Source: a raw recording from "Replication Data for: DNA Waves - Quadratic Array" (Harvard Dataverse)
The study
Solutions of purified, fluorescently stained DNA are driven by pressure through a square array of fixed micropillars and filmed. DNA length (1 to about 166 kbp), concentration, buffer and pressure vary between recordings. It is cell-free: nothing is alive or enzymatically active.

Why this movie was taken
It is one of many recordings made to compare flow of DNA solutions across these conditions, and was not chosen for what it shows, so it may be uneventful. Here: 1 kbp DNA, 422 ng/µL, 5x TE with beta-mercaptoethanol (inferred 3%), nominal 200 mbar; when pressure was switched on or off is unknown. Widefield fluorescence, 10x, mid-array (inferred). Grey is DNA-bound dye (YOYO-1 per the paper); brightness roughly follows local DNA amount and illumination. Pillars (pitch about 18 µm) and walls are dark; single molecules are not resolved. About 1.60 µm/pixel (inferred). 225 consecutive raw frames, 21.0 ms apart, 19 ms exposure, 27.62 to 32.33 s of a 60 s recording. One fixed contrast, gamma 0.8; brightness is not comparable between movies. Flow direction along the channel is not recorded, and fluid can pass several pillars between frames.

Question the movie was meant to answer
How is DNA fluorescence distributed between the pillars under this condition, and does the distribution change over time or stay the same?

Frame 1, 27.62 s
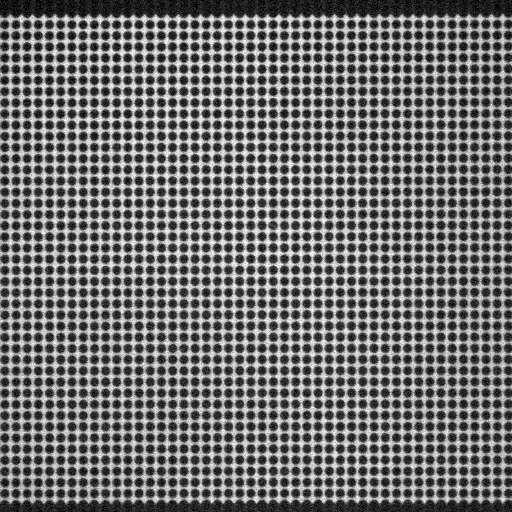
This is a cell-free polymer solution: purified 1 kbp DNA carrying an intercalating dye, in a channel packed with a square lattice of solid pillars. Pressure drives liquid through the connected gaps, so DNA is sheared along pillar surfaces and stretched where flow narrows and widens. In related work, long DNA at sufficient concentration stores enough elastic stress in such arrays to produce vortices and travelling bands of uneven concentration. A 1 kbp duplex is only about 0.34 µm in contour, a few persistence lengths, so it should coil little, entangle weakly and relax within roughly a millisecond or less. At 422 ng/µL I estimate the molecules are near or below overlap. The recording tests whether this short DNA stays evenly mixed under flow.

At this moment DNA fills the pore space nearly uniformly. Dye signal is similar from wall to wall, and the close-up shows no bands, depleted lanes or consistent bright side to the pillars. The slightly brighter junctions between four pillars probably reflect their wider openings and less blurring from dark pillars rather than DNA accumulation; the fine grain looks like noise. One frame cannot show whether the solution is moving, because uniformly labelled fluid looks the same flowing or at rest.

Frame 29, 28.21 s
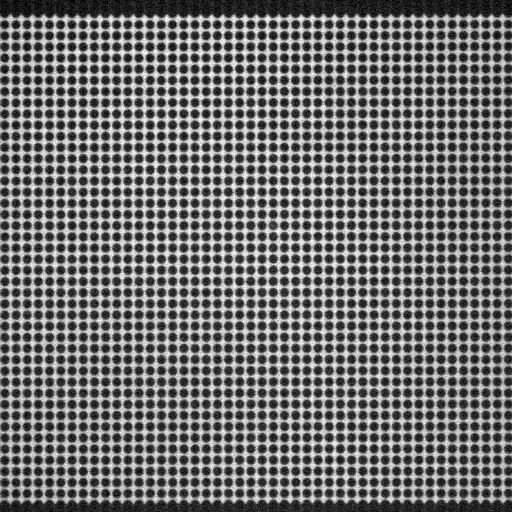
The DNA stayed evenly spread through the pore space over this 0.59 s. No band, depleted lane or pillar-side asymmetry appears or travels, and even where the signal varied most, the differences are only grain that changes from frame to frame.

The interval is hundreds of times longer than my estimated relaxation time for a 1 kbp duplex, so the molecules had ample time to respond to any flow. I estimate that DNA this size diffuses at no more than roughly 10 µm²/s, so a molecule wanders at most about 3 µm in that time. Diffusion could therefore blur differences within a single gap, but not erase bands several pillars wide. Their absence suggests that such bands are not forming here, or are too faint to detect. This fits short DNA storing too little elastic stress to disturb the flow, but fluid at rest would look the same, so the frames cannot yet separate the two.

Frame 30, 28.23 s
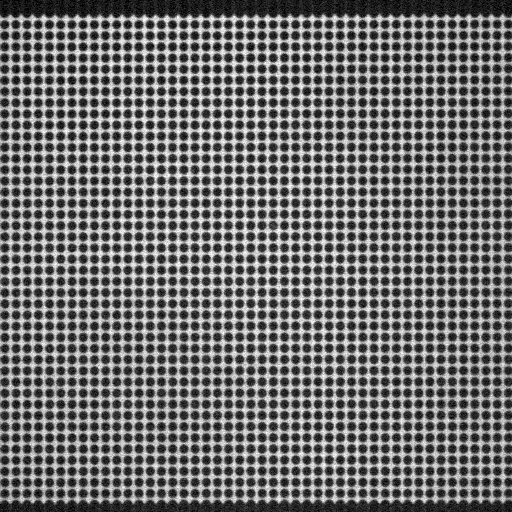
The DNA solution did not visibly change over this single 21 ms step: the pore space stays evenly filled from wall to wall, with no band, depleted lane or bright pillar side appearing.

The short interval does help interpret the fine grain. At the diffusion rate assumed earlier, a 1 kbp molecule wanders only about 0.6 µm in 21 ms, less than a pixel, so a real pixel-scale clump of DNA in still fluid should reappear in nearly the same place. Instead the grain is redrawn between frames, which fits detection noise, although flow carrying faint clumps away would also scramble it. The 19 ms exposure averages over nearly the whole interval, so fast-moving unevenness could be smeared out, but a steady build-up or depletion beside the pillars should survive, and none is seen. Whether the fluid is moving remains unresolved.

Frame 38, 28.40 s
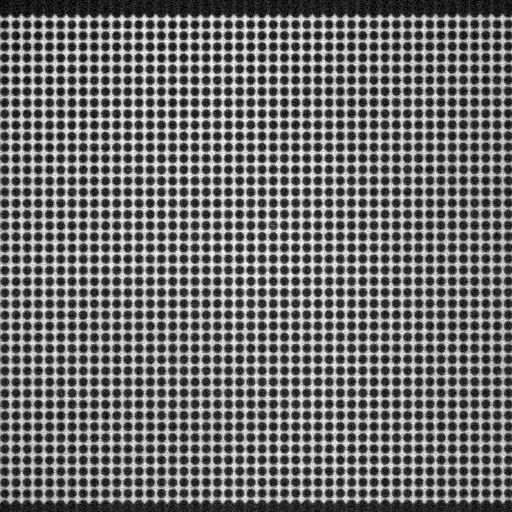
The DNA solution did not visibly change over this 0.17 s: dye-labelled DNA fills the gaps evenly, and no band, depleted lane or bright pillar side forms or passes through, even briefly. The largest differences remain at the level of the frame-to-frame grain.

The even distribution does not require the fluid to be still. With relaxation in about a millisecond or less, as I estimated, a 1 kbp duplex would need shear rates of roughly a thousand per second or more to be strongly aligned or stretched. Below that, thermal motion would reorient it faster than the flow deforms it, so it would probably follow the liquid with little elastic stress, and steady flow would leave the concentration uniform. Without a measured velocity I cannot say which side of that limit this solution is on, so weak elasticity and absent flow both remain possible.

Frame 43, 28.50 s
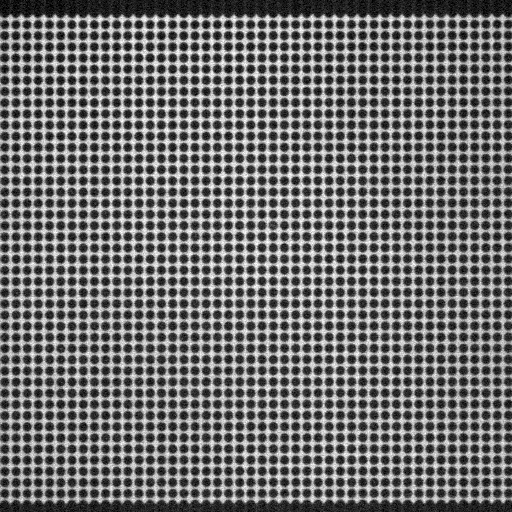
The DNA solution did not visibly change over this 0.10 s. Dye-labelled DNA still fills the gaps evenly from wall to wall, and no band or depleted lane forms or moves past the pillars.

The closer view does add one qualification to the earlier description of uniformity: the signal falls slightly along the channel toward the right-hand end of the view. This shallow dimming spans many pillars and stays in place, with no front advancing, so it is probably uneven illumination rather than less DNA. A dilute region carried by the liquid should shift if the solution is flowing quickly. In still fluid, however, a real gradient this broad would also persist, because diffusion moves a 1 kbp duplex only about a micrometre in this time. The dimming therefore does not reveal whether the fluid is moving, and it gives no sign of elastic stress redistributing the DNA.

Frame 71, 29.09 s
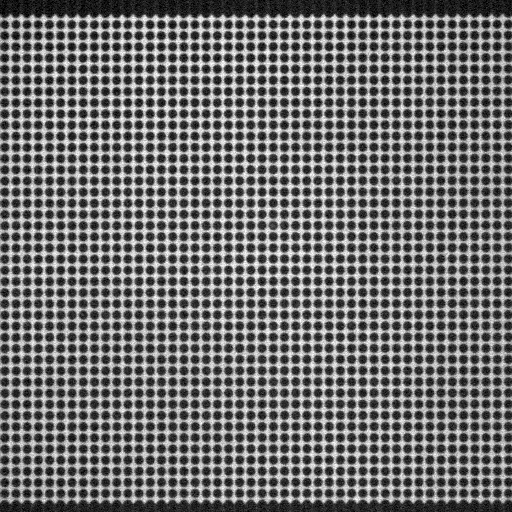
The DNA solution did not visibly change over this 0.59 s: dyed DNA fills the gaps evenly, and no band, depleted lane or bright pillar side forms or passes, even briefly. The shallow dimming toward the right-hand end stays in place. The view is about 46 pillars, or 0.8 mm, long, so liquid moving faster than roughly 1.4 mm/s would have been wholly replaced in this interval. Under such flow, a fixed gradient would point to illumination rather than DNA content; in slower or still fluid, that argument is weaker.

The dye also offers a possible clue to movement, because exposed YOYO-1 should gradually bleach in trapped liquid, while flow would bring in fresh molecules. The signal does not visibly fade, which is compatible with replenishment, but the bleaching rate here is unknown and may be too slow to show. The steadiness therefore supports stable mixing without proving flow.

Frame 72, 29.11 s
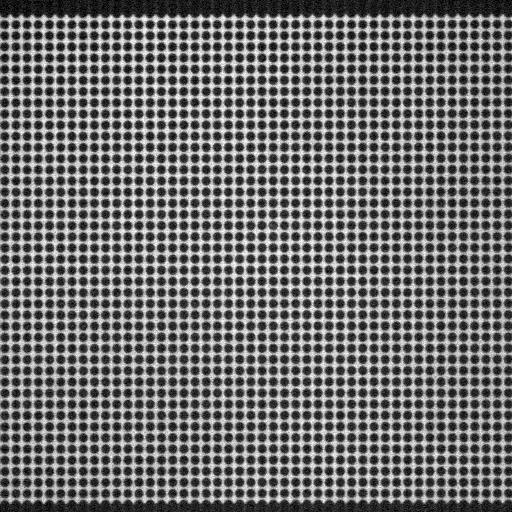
The DNA solution did not visibly change over this 21 ms step. Dyed DNA still fills the gaps evenly, and no band, depleted lane or bright pillar side forms, so there is still no sign of elastic stress redistributing these short molecules.

One pillar near mid-array is slightly less dark than its neighbours in both frames. Recordings of the same solution from 50 to 2000 mbar show the same pillar about equally bright, so the liquid neither feeds nor strips this feature. It is probably a moulding defect, a thin film of solution over the pillar's end, or a firmly held DNA deposit. Because it stays on one pillar, it is not a concentration pattern carried by the liquid. It also acts as a rough internal check: a weak, fixed difference about the size of one pillar survives the frame-to-frame grain. A steady DNA build-up of similar strength in the gaps, where the grain is only slightly coarser, should therefore also be detectable, and none appears. Fluid movement remains undetermined.

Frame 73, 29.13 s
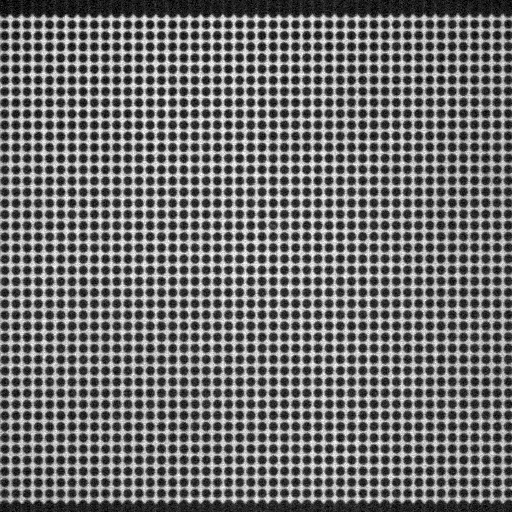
The DNA solution did not visibly change over this 21 ms step: dyed DNA still fills the gaps evenly, and no band, depleted lane or bright pillar side appears.

The stated concentration helps explain why the solution looks so smooth. At 422 ng/µL, I estimate about 400 one-kilobase-pair molecules per cubic micrometre, so the fluid over one pixel holds roughly a thousand for each micrometre of depth. In a similar array about 11 µm deep (PMC10893274), that would be some ten thousand molecules, whose number should vary thermally by only about 1%. The grain in the gaps is closer to a tenth of the signal, so it is probably mostly detection noise, not DNA clumping. A concentration pattern would need many molecules to move together, as elastic stress can drive in long-DNA solutions, and no such collective movement is seen.

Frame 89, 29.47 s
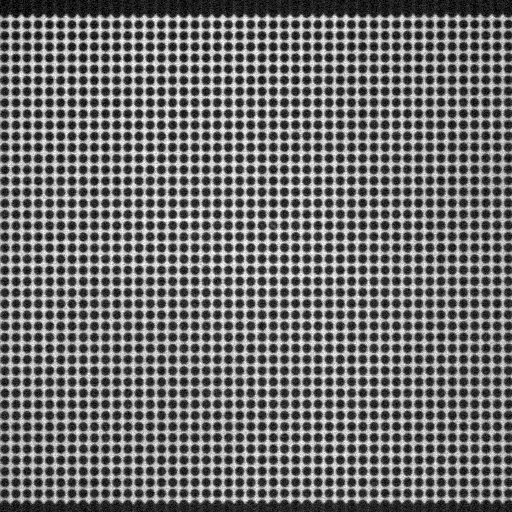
The solution is flowing: a brightly stained object, probably a DNA aggregate or dye-binding debris, runs along one straight lane between pillar rows. It enters at the left end about 63 ms before this frame and has since advanced about 0.25 mm, moving some 80 µm from each frame to the next, or close to 4 mm/s. Each 19 ms exposure smears it along about four pillars (roughly 72 µm), which independently gives a similar speed. Its straight path fits laminar flow rather than a vortex, at least in that lane.

The bulk DNA stays evenly spread meanwhile. Gaps in a similar square array are about 4 µm wide (PMC10893274), so I estimate shear of one to four thousand per second, enough for 1 kbp DNA to begin aligning, yet no bands appear. Weak elasticity is therefore now a better explanation than still fluid. Liquid at this speed crosses the view in about a fifth of a second, so the fixed dimming is most likely illumination, and motion would blur small clumps along the lanes.

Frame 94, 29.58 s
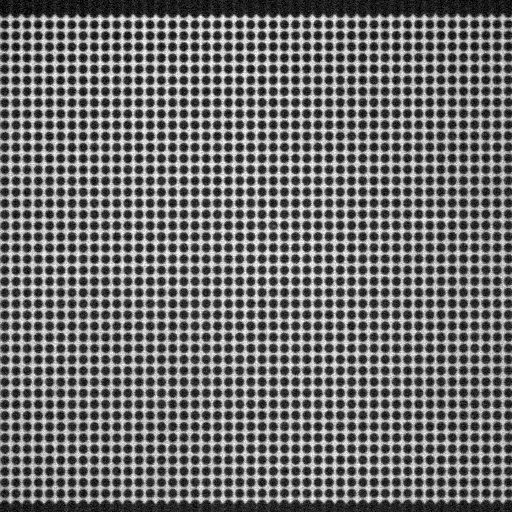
The flow is steady and straight. The bright object noted earlier stays in the same lane between pillar rows and moves downstream by about 4 to 5 pillars per frame, roughly 23 pillars (0.4 mm) in 105 ms. That regular advance confirms it is one object and refines its speed to about 4 mm/s, left to right. It neither stalls nor drifts sideways, as expected for laminar flow and unlike transport by a vortex, though it samples only one lane, whose centre is probably faster than the mean flow.

The bulk DNA remains evenly spread. At this speed liquid passes one pillar spacing in about 4.5 ms, during which a 1 kbp duplex would diffuse only some 0.3 to 0.4 µm. Diffusion would therefore be too slow to erase concentration bands as they are carried past. Their absence suggests that these short molecules store too little elastic stress to form detectable bands.

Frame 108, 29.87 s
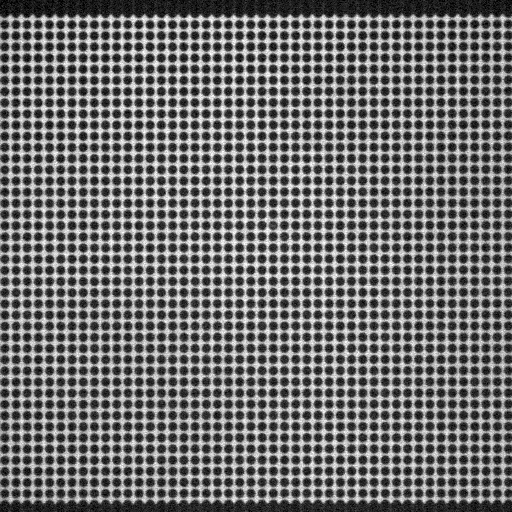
The dyed DNA stays evenly spread, and no band, depleted lane or bright pillar side forms or passes. The bright object crosses its last few pillars at unchanged speed and leaves the downstream end within two frames, without a visible trail or deposit. No tracer then marks the flow, but if that speed held, liquid in the fast lanes moved about 1.2 mm over this 0.29 s, more than one length of the view. The solution that replaced it is just as even, while the dimming and the slightly bright pillar stay put, supporting illumination and something fixed to that pillar.

In recordings of the same solution, similar objects run the same way at about 0.9 mm/s under 50 mbar and about 2 mm/s under 100 mbar. Speed nearly proportional to pressure is what a simple, weakly elastic liquid would show. At this speed and scale, assuming water-like viscosity, I estimate a Reynolds number of a few hundredths. Inertia is therefore too weak to create vortices, leaving polymer elasticity as the likely route to instability. These short duplexes probably supply too little of it.

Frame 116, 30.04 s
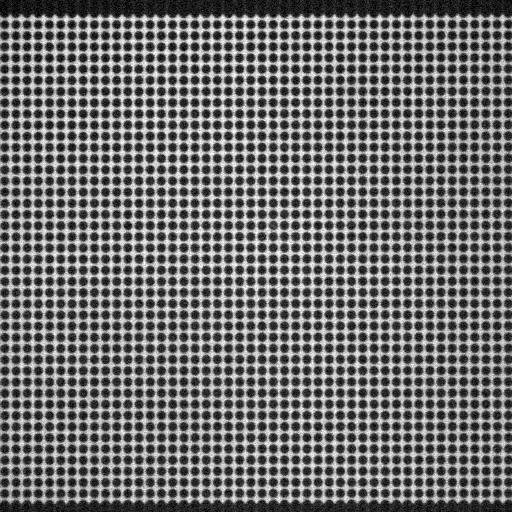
The DNA solution did not visibly change over this 0.17 s: dyed DNA still fills the gaps evenly, and no band, depleted lane or bright pillar side forms or passes. No tracer crosses the view, so the flow is not directly visible here. If the earlier 4 mm/s persisted, fast-lane liquid moved about 0.7 mm, replacing most of the solution in view with equally uniform solution.

The fixed dimming lies at the downstream end, which raises a second explanation: YOYO-1 could bleach as DNA crosses the illuminated field, because each molecule farther along has been exposed for longer. That decline should deepen in slow flow and vanish in fast flow. Recordings of the same solution from 50 to 2000 mbar instead show the same profile along the channel to within about 1%, although the fall here is about 12%. Uneven illumination or light collection is therefore the cause, not bleaching or a loss of DNA, so there is still no sign of elastic redistribution.

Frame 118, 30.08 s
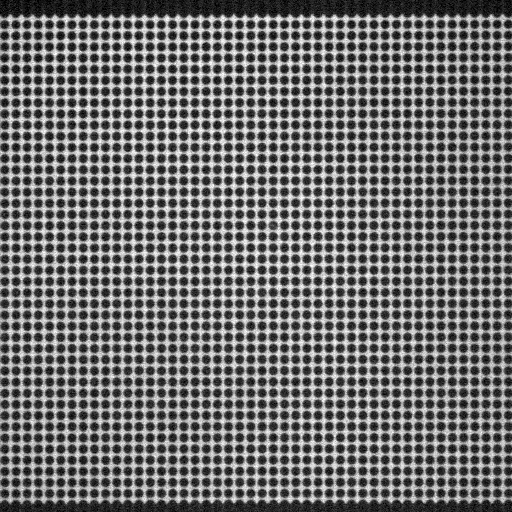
The DNA solution did not visibly change over these 42 ms. Dyed DNA stays evenly spread through the gaps, and the close-up shows only redrawn grain, with no band, depleted lane or bright pillar side forming or passing. No tracer crosses the view.

If the earlier 4 mm/s still held, fast-lane molecules passed about nine pillars in this time, with one squeeze-and-widen cycle roughly every 4.5 ms. My estimate of a millisecond or less for relaxation of a 1 kbp duplex means that any alignment gained in one gap would be mostly lost before the next. Stress would then not add up from pillar to pillar. DNA of 100 kbp or more, which relaxes over a large fraction of a second or longer in other work, would carry its deformation through many pillars. This loss of memory is a probable reason why these short molecules stay evenly distributed.

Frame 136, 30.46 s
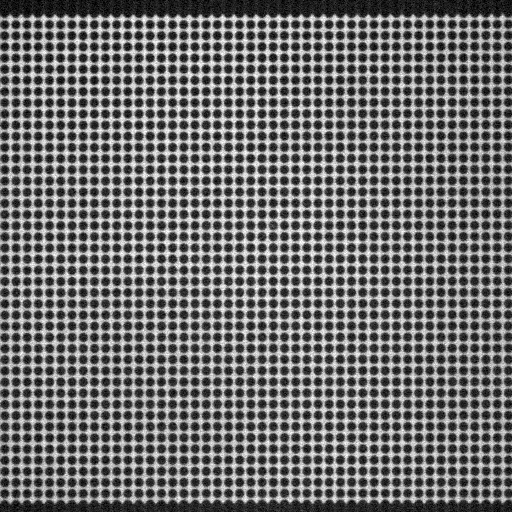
The DNA solution did not visibly change over this 0.38 s: dyed DNA stays evenly spread, with no band or depleted lane forming or passing. At the earlier 4 mm/s, a similar bright object would need about 0.2 s to cross, long enough to be caught, and none appears. Such objects therefore seem rare.

The gaps between successive pillars in a row are informative because they lie out of the main stream. Liquid there should move slowly, and a 1 kbp duplex would probably need one to two seconds to diffuse across one. These sheltered gaps are about 5% brighter than the narrow points of the open lanes. In recordings of the same solution from 50 to 2000 mbar the difference is a similar 5 to 7% and does not grow steadily with speed, so it probably comes from pillar shape or optics rather than DNA trapped by the flow. Beyond such small offsets, DNA is neither visibly held in the slow liquid nor driven out of it, although blur from neighbouring pillars could hide a few percent.

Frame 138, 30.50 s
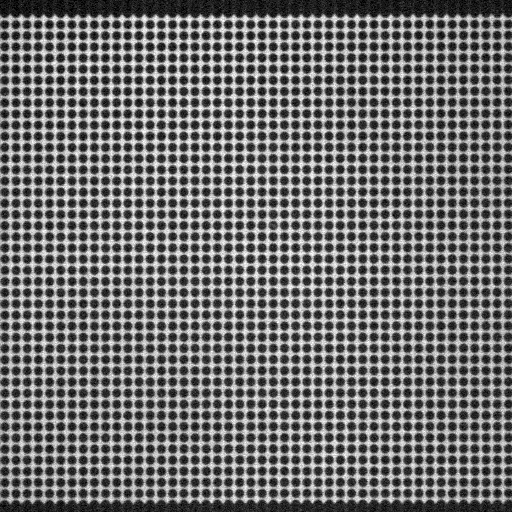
The DNA solution did not visibly change over these 42 ms. Dyed DNA stays evenly spread between the pillars, the close-up shows only redrawn grain, and the slightly bright pillar keeps its place. No tracer crosses, so flow is not directly visible here.

"Evenly spread" needs a limit of scale, particularly for my earlier statements that no depletion lies beside the pillars. A 1 kbp duplex has a radius of gyration of roughly 0.06 µm, and the salt in 5x TE should screen its charge within about 1 to 2 nm, so a pillar surface would probably exclude molecules from a layer only about that thick. That is far below one 1.6 µm pixel and would vanish in the blurred pillar edges. The frames therefore argue against strong or changing DNA redistribution across whole gaps or many pillars, as elastic instability could produce, but they cannot test for a thin depleted skin on each pillar.

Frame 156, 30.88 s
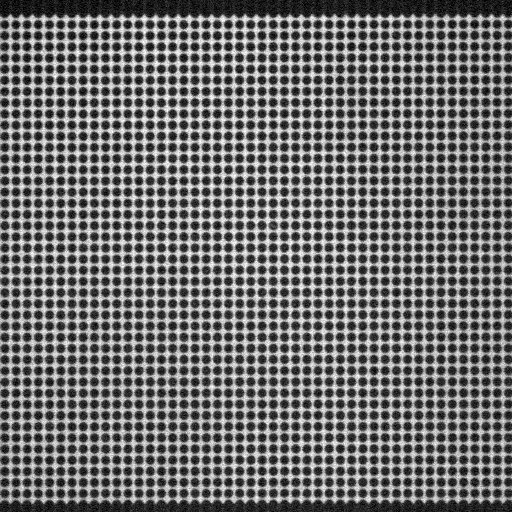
The DNA solution did not visibly change over this 0.38 s: dyed DNA stays evenly spread, no band or depleted lane forms or passes, and no tracer crosses. If the earlier 4 mm/s persisted, fast-lane liquid advanced about 1.5 mm, nearly two view lengths, so equally even solution kept replacing it.

This evenness is less direct evidence about elastic stress than I sometimes implied. The dye mainly reports how much DNA is present. YOYO-1 lies roughly perpendicular to the helix axis, so aligned molecules could differ somewhat in brightness under polarised light, but probably little under ordinary widefield illumination. Modest alignment in the gaps could therefore go unseen, and a vortex circulating uniformly mixed DNA would also leave no pattern. The straight path of the earlier bright object remains the only direct evidence against vortices, and only for one lane. What the frames do support is that any elastic stress present does not detectably redistribute these short molecules.

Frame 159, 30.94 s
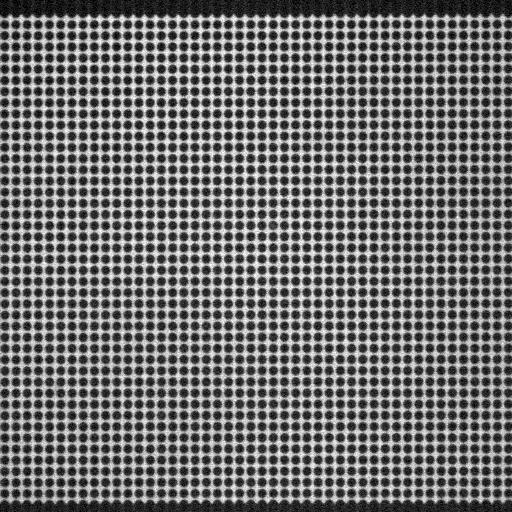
The DNA solution did not visibly change over these 63 ms: dyed DNA stays evenly spread, the grain is redrawn in each frame, and no band, depleted lane or tracer passes. If flow continued at the earlier 4 mm/s, fast-lane liquid moved about 14 pillars with no unevenness for the dye to reveal.

The size of the molecules explains how little they interfere with one another. A duplex 0.34 µm long with a typical 50 nm persistence length should have a radius of gyration near 0.06 µm, so 400 coils per cubic micrometre would fill roughly 0.4 of the volume, near or below overlap. Even where they touch, chains only a few persistence lengths long can hardly loop around one another and would slip free quickly. Lambda-phage DNA, about 48 kbp, is about four times above overlap at almost the same mass concentration (PMC10893274). Longer DNA would thus give similar total dye signal while overlapping far more, so chain length, rather than amount of DNA, is the likelier reason for the uniformity here.

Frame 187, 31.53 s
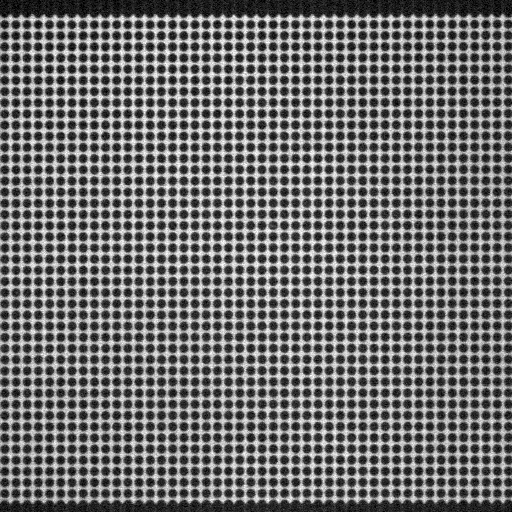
The DNA solution did not visibly change over this 0.59 s, and no bright object crosses to show the flow directly. Each lane's share of the signal stays steady to within about 0.2%. If the earlier 4 mm/s held, fast-lane liquid advanced about 2.4 mm, nearly three view lengths.

If the view is mid-array, as inferred, the arriving DNA has already passed many pillars, so a disturbance that grows from pillar to pillar had room to develop. The uniformity does have a small limit. Relative to the same solution at 50 mbar, lanes beside the walls are brighter, by up to about 4%, and a broad group on one side of mid-channel is about 2% dimmer. These faint stripes are equally strong along the whole view, so they do not grow between pillars. They are probably slight unevenness inherited from upstream, because diffusion from one lane to the next would take ten seconds or more, although pressure may also alter the channel slightly. In other work, DNA shorter than the row spacing formed no waves (PMC10893274), and this DNA is about fifty times shorter than that.

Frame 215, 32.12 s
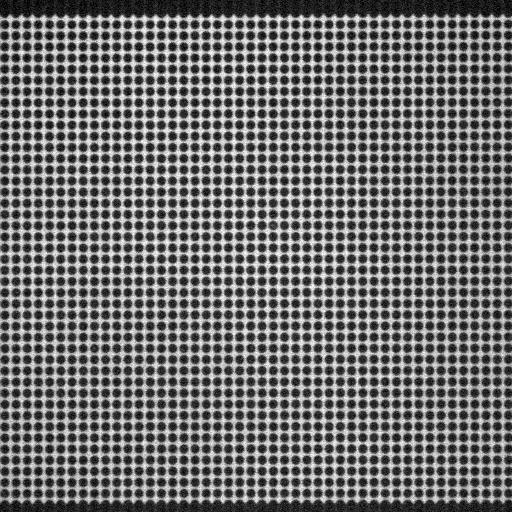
The DNA solution did not visibly change over this 0.59 s: dyed DNA stays evenly spread through the gaps, and the close-up shows only redrawn grain, with no band or depleted lane forming or passing. No bright object is seen crossing, so continued flow is inferred from the earlier 4 mm/s rather than shown here.

Small, barely touching coils like these probably relax in a few tenths of a millisecond or less. Shear of one to four thousand per second would therefore align them only modestly, and they would lose that alignment well within the 4.5 ms needed to pass one pillar spacing. Lambda-phage DNA relaxes in about 1.4 s in the same buffer (PMC10893274), thousands of times longer, and so would stay deformed across hundreds of pillars. Weak elastic stress therefore remains the likeliest reason that the distribution has stayed even throughout the frames examined.

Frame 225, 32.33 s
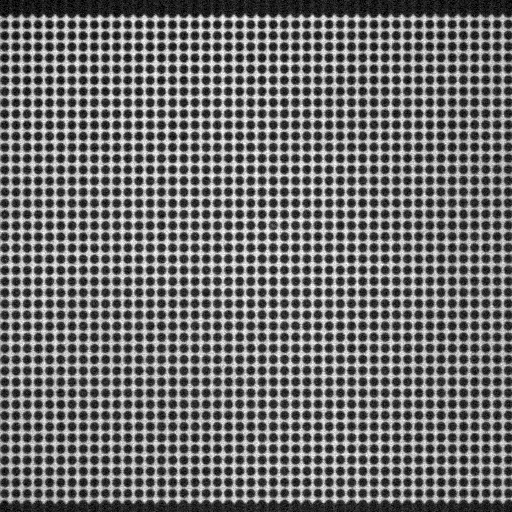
The DNA solution did not visibly change over this last 0.21 s. Dyed DNA stays evenly spread from wall to wall, the shallow downstream dimming and the slightly bright pillar keep their places, and no band, depleted lane or tracer passes. If the earlier 4 mm/s persisted, fast-lane liquid advanced about 0.8 mm, roughly one view length.

Across the recording, the distribution therefore stays the same: a travelling band of even 0.2% should have stood out, and each lane kept its share of the signal to within about 0.2%. The one bright object showed straight, steady flow in its lane. With relaxation of a few tenths of a millisecond or less and shear of one to four thousand per second, the Weissenberg number (relaxation time multiplied by shear rate) would be a few tenths to about one. Intercalated YOYO-1 lengthens DNA somewhat, but probably not enough to change that picture. Short duplexes that mostly relax between pillars remain the likeliest explanation, although comparison with longer DNA at a matched concentration and flow speed would be needed to test it.

